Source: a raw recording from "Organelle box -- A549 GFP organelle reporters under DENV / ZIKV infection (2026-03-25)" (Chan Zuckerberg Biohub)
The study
Live A549 human lung adenocarcinoma cells, each well carrying one GFP-tagged marker (NPM1, H2BC21, ACTB, SLC3A2 or G3BP1), were imaged in 3D every 6 h under Dengue infection, Zika infection or no infection (two control wells). The collection lets one marker be compared across conditions.

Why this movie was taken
It is one of nine SLC3A2 fields from the Zika well (D4), not chosen for its content; fields of a well may overlap and are not independent replicates. Left: GFP-tagged SLC3A2, a plasma membrane marker, as a maximum projection that may not span the cells' whole depth, shown with gamma 0.7 and fixed contrast; the brightest parts can saturate. Right: label-free phase of the same field, one plane, reconstructed from brightfield. Both panels are grey. 0.353 µm per pixel. Only 4 frames, at 0, 6, 12 and 18 h after the first; filming began a few hours after virus was added, exact time and dose not given. No channel shows which cells are infected. Cells can move, divide or detach unseen between frames. No correction for bleaching, drift or focus was added.

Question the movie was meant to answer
Do the SLC3A2-GFP signal, cell shape or cell number change over 18 h in a Zika-exposed well, and if so, how?

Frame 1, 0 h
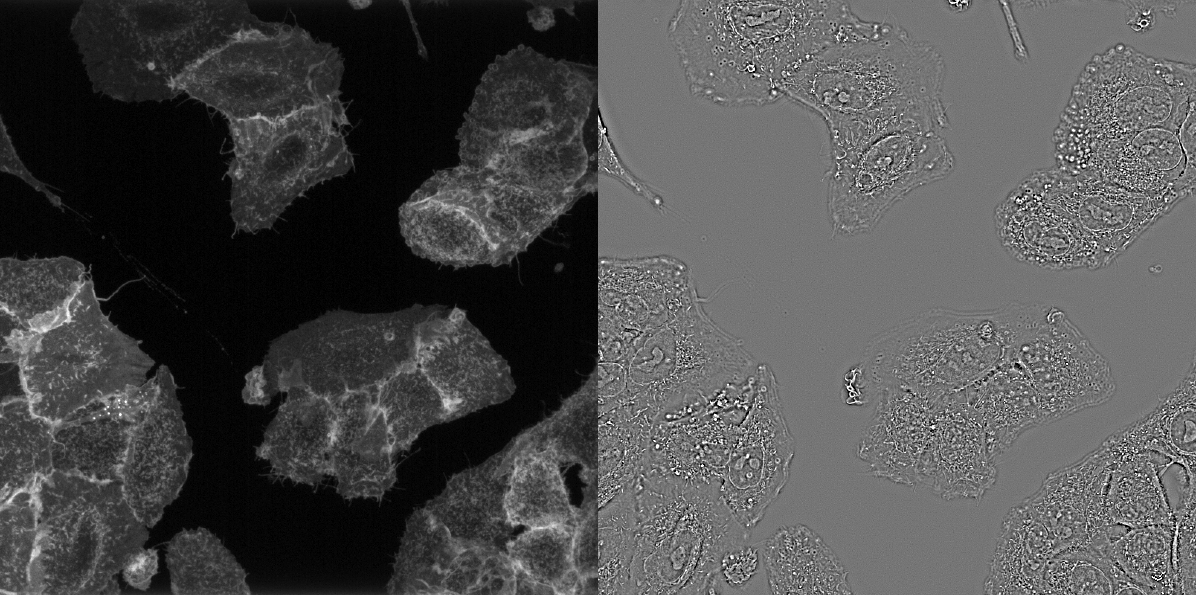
These A549 cells are epithelial-like lung cancer cells that spread flat and gather in islands, and SLC3A2 (CD98 heavy chain) sits in their plasma membrane. From other work, SLC3A2 pairs with light chains such as LAT1 and xCT to bring amino acid exchangers to the surface, and it also supports integrin signalling. Zika virus enters by endocytosis and copies its RNA on remodelled ER, competing for the host's membrane and protein synthesis. The movie asks whether that burden alters surface SLC3A2, cell shape or survival.

A few hours after virus addition, most cells look attached and well spread, with intact nuclei and nucleoli in phase. SLC3A2-GFP outlines their contacts, where two membranes meet, overlap or stand upright, so the projection sums more membrane; brightness there need not mean enrichment. Short flecks across the cell tops are probably microvilli or small ridges, and fine filopodia or retraction fibres fringe the free edges. Faint membrane tracks on bare substrate suggest that cells have recently migrated. Signal differs between neighbours, probably through expression or cell height. Some cells at the upper right carry rounded vesicles or small blebs at their margin, and a few compact bodies beside islands may be dying cells or fragments. Neither identifies infection, so this is the baseline.

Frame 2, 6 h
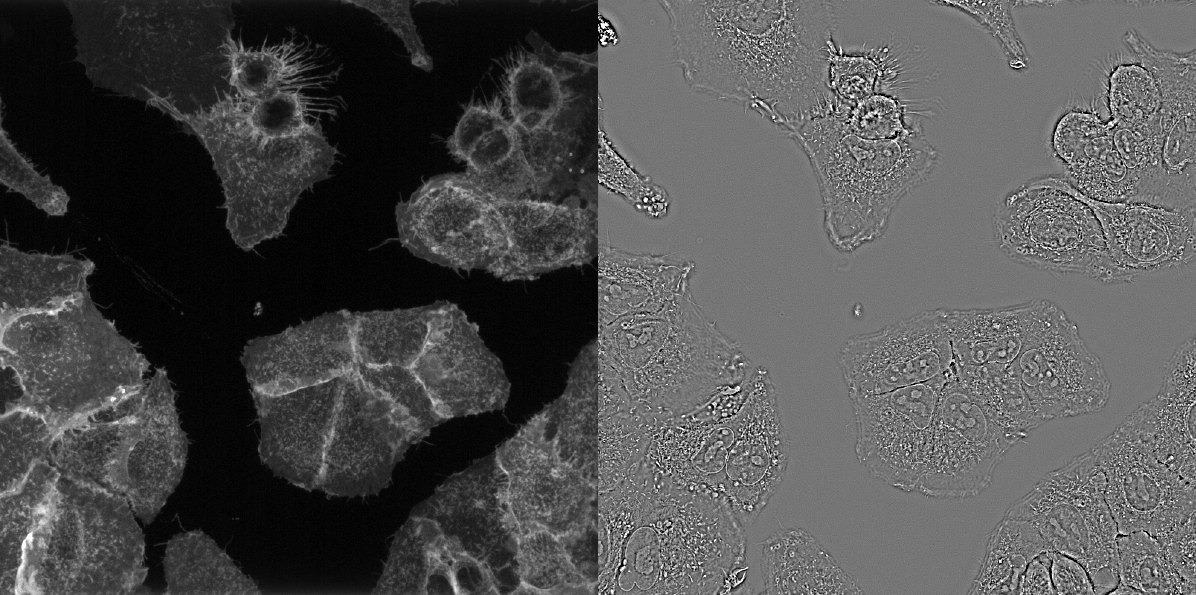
Several cells have rounded up, and division is the likeliest reason. In the upper island, a flat cell has been replaced by two small, equal, round cells side by side, probably daughters that have not yet respread. Their long SLC3A2-positive threads are retraction fibres, membrane tethers left on old adhesion sites as a cell rounds. In the upper-right island, a close pair and another round cell occupy the place of the vesicle-bearing cells; the pair may also be daughters. Virus-induced rounding remains possible, since DNA is unlabelled. SLC3A2 rims these cells because their membrane stands upright; their dark centres suggest the projection misses their tops, not that SLC3A2 is lost.

In the central island, a new contact crosses the area of the broad upper cell, with a nucleus on each side, consistent with an unseen division. Contacts there are straighter and more continuous. Two compact bodies beside islands are gone, probably detached or moved. Most cells remain spread and SLC3A2-positive, with no widespread damage.

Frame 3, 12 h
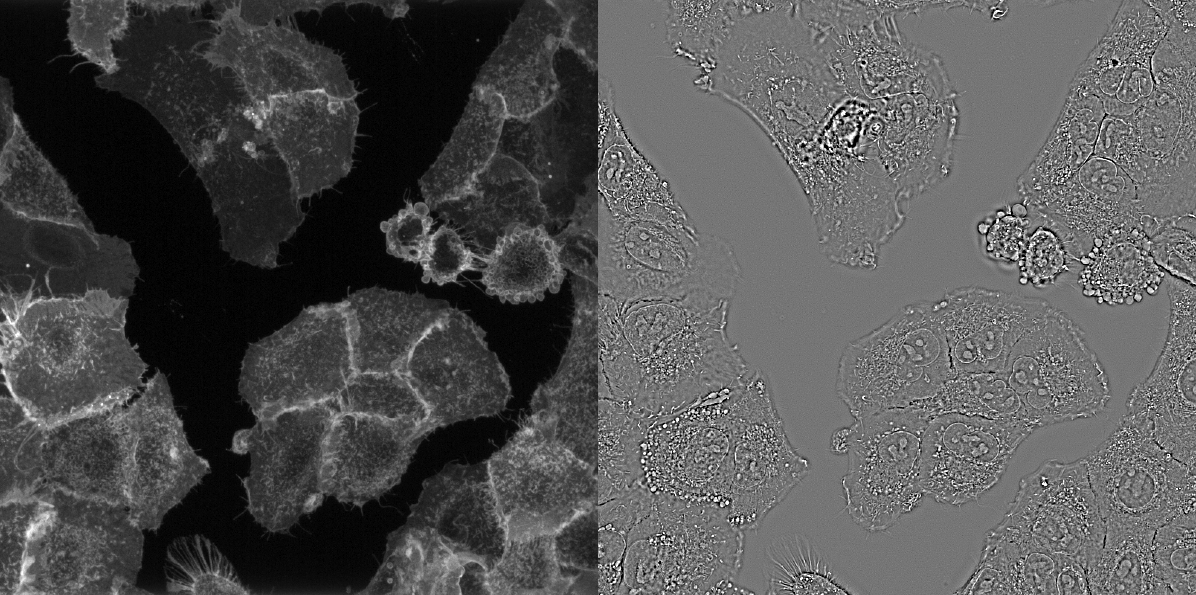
Two of the spread cells at the lower edge of the upper-right island are no longer there as such; three rounded cells covered in SLC3A2-positive blebs now sit in about their place. Blebs form where pressure pushes membrane away from a weakened actin cortex, in apoptosis but also in cytokinesis and early respreading. The two small neighbours could be daughters. The larger cell still shows a round nuclear outline in phase, so it is neither in mid-mitosis nor visibly breaking up. Uninfected cells in this experiment can also be rimmed with blebs, so death, viral or not, is possible but not favoured.

Flat cells sharing a bright contact occupy the site of the upper island's round pair, and the upper-right round cells have also given way to flat ones, which supports division. The upper island's count does not close, however. At 6 h the pair sat on a third, flat cell; now only two cells of similar SLC3A2 level are visible there, and the dimmer neighbour has spread over the flat cell's ground. A refractile body with SLC3A2-bright clumps lies between them. One cell has probably died or been engulfed, though overlap could hide it.

At the lower edge of the field, a once-flat cell has drawn back onto a fan of retraction fibres, perhaps rounding to divide. The central island keeps its six cells and contacts, though its two lower cells have parted at the outer edge. Refractile vesicles, already present beside one left-island cell, now ring its margin; its nucleus is large and intact. They may be small blebs, vacuoles or lipid.

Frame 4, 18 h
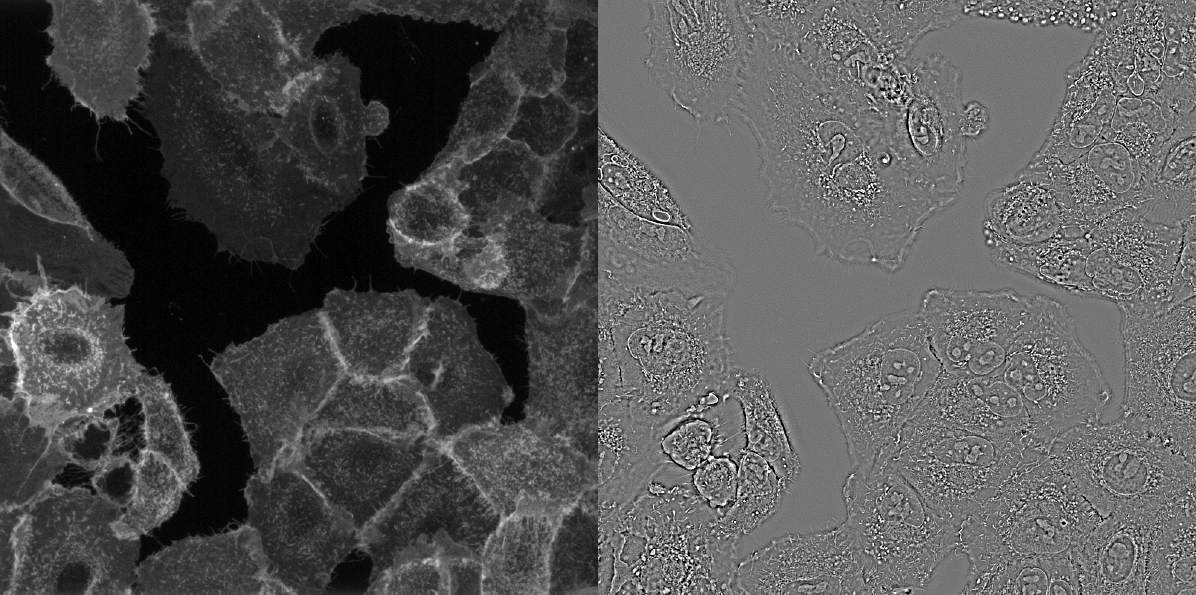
In the left island the vesicle-ringed cell has most likely divided. Two compact, nearly equal bodies touch at its site, smooth-edged and free of blebs, and SLC3A2-positive retraction fibres cross the ground it gave up. Dividing pairs in the uninfected wells look the same. In other cells, such fibres keep a rounded cell anchored and guide its daughters as they respread (PMC7614879). The neighbour on the free edge has been replaced by two spread cells, each with a nucleus and sharing a contact, so four cells now stand where two did. Death with retraction is not excluded without a DNA or death marker, but this gain argues against it. The cell above is about a quarter brighter in SLC3A2 yet covers about the same ground, so it has more folded or thicker membrane, or more protein, rather than a smaller footprint.

The central island has joined its lower-right neighbours. Its six cells remain, and the lower two have spread across the gap, building SLC3A2-lined contacts where membranes now meet or overlap. Their shared border is continuous again, so the parting at 12 h was temporary.

At the upper-right island, spread and partly rounded cells with visible nuclei occupy the blebbing cells' site, which favours division and respreading over death, though cells cannot be matched one to one. In the upper island the dim cell has spread wider over two nuclear outlines, and a patch of refractile material and bright, folded SLC3A2 membrane lies near the former refractile body.

Over 18 h, shape changes are local and mostly reversible, with no general SLC3A2 loss or cell depletion. Uninfected wells show similar changes, so none points to Zika.

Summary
A549 cells spread as islands, holding to the substrate and to each other, and SLC3A2 in their plasma membrane reports edges, contacts and surface protrusions. At 0 h most cells were flat and outlined by SLC3A2. At 6 h round cells, some paired and trailing retraction fibres, appeared in the upper and upper-right islands; by 12 h flat cells filled both sites, which fits division and respreading. One upper-island cell was no longer accounted for at 12 h, and a refractile body with SLC3A2-bright clumps lay there, so one death or engulfment is likely. The central island gained a contact by 6 h, probably through an unseen division, opened a cleft between its lower cells by 12 h, and by 18 h had closed it and joined the lower-right cells. Three blebbing cells beside the upper-right island at 12 h gave way to spread and partly rounded cells at 18 h. In the left island, two cells at 12 h were followed by four at 18 h, two of them a compact pair on retraction fibres, which also fits division. Elsewhere, the cells stayed attached and continued to spread.

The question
Partly answered. Cell shape changed repeatedly but locally, through rounding (6 h), blebbing (12 h) and a further round pair (18 h), most of it explained by division and respreading. SLC3A2-GFP stayed at the surface in all four frames. Its mean signal over cell-covered area varied by only about 6% (3% lower at 18 h than at 0 h), while cells came to cover about 80% of the field instead of 56%. In three uninfected fields the same measure rose by roughly 13 to 38%, and in two other Zika fields by 15 to 26%, so the flat signal here is a difference between fields and not a Zika effect; overlap and cell height also influence it. Cell number rose locally, with one probable loss, but cells crossing the edges and 6 h gaps prevent a firm count. Nothing seen here distinguishes the Zika well: uninfected wells also show spreading, round pairs on retraction fibres and bleb-rimmed or vesicle-rich cells. A small or delayed effect is not excluded, because infected cells are unmarked and only a few fields were compared. Ordinary A549 cells kept their confluency for 6 days after low-dose Zika in other work (PMC7349056), so little death over this time would not be surprising.

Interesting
1. Vesicles before rounding. Refractile vesicles or blebs rimmed an upper-right cell at 0 h and a left-island cell at 12 h, and at each site round, probably dividing cells stood 6 h later. Zika can cause ER-derived vacuoles and paraptosis-like death in other cells (PMC6971992), but uninfected cells here carry similar vesicles. Two cases may be chance; low confidence. Test: faster imaging with DNA, ER, lipid and viral-antigen markers, scoring division and death after vesicle formation in all wells.

2. A missing cell in the upper island. The refractile body at 12 h lies beside a broad, dim cell that takes over the lost cell's ground and at 18 h seems to contain two nuclear outlines. Death and clearance by a neighbour, cell-in-cell engulfment, failed cytokinesis or simple overlap could explain this. Moderate confidence that a cell is lost, low in how. Test: 3D membrane and DNA imaging with mixed cell labels and a death marker.

3. Lobed nuclei. The upper middle cell of the central island has what looks like one notched, two-lobed nucleus, not clearly two nuclei, and its neighbours' nuclei are lobed too; an upper-right cell at 12 h shows two or three touching outlines. Dented nuclei also occur in an uninfected well, so this may be a trait of the line. Moderate confidence in the shapes, low in the cause. Test: label DNA and compare lobed and multinucleate cells across the wells.

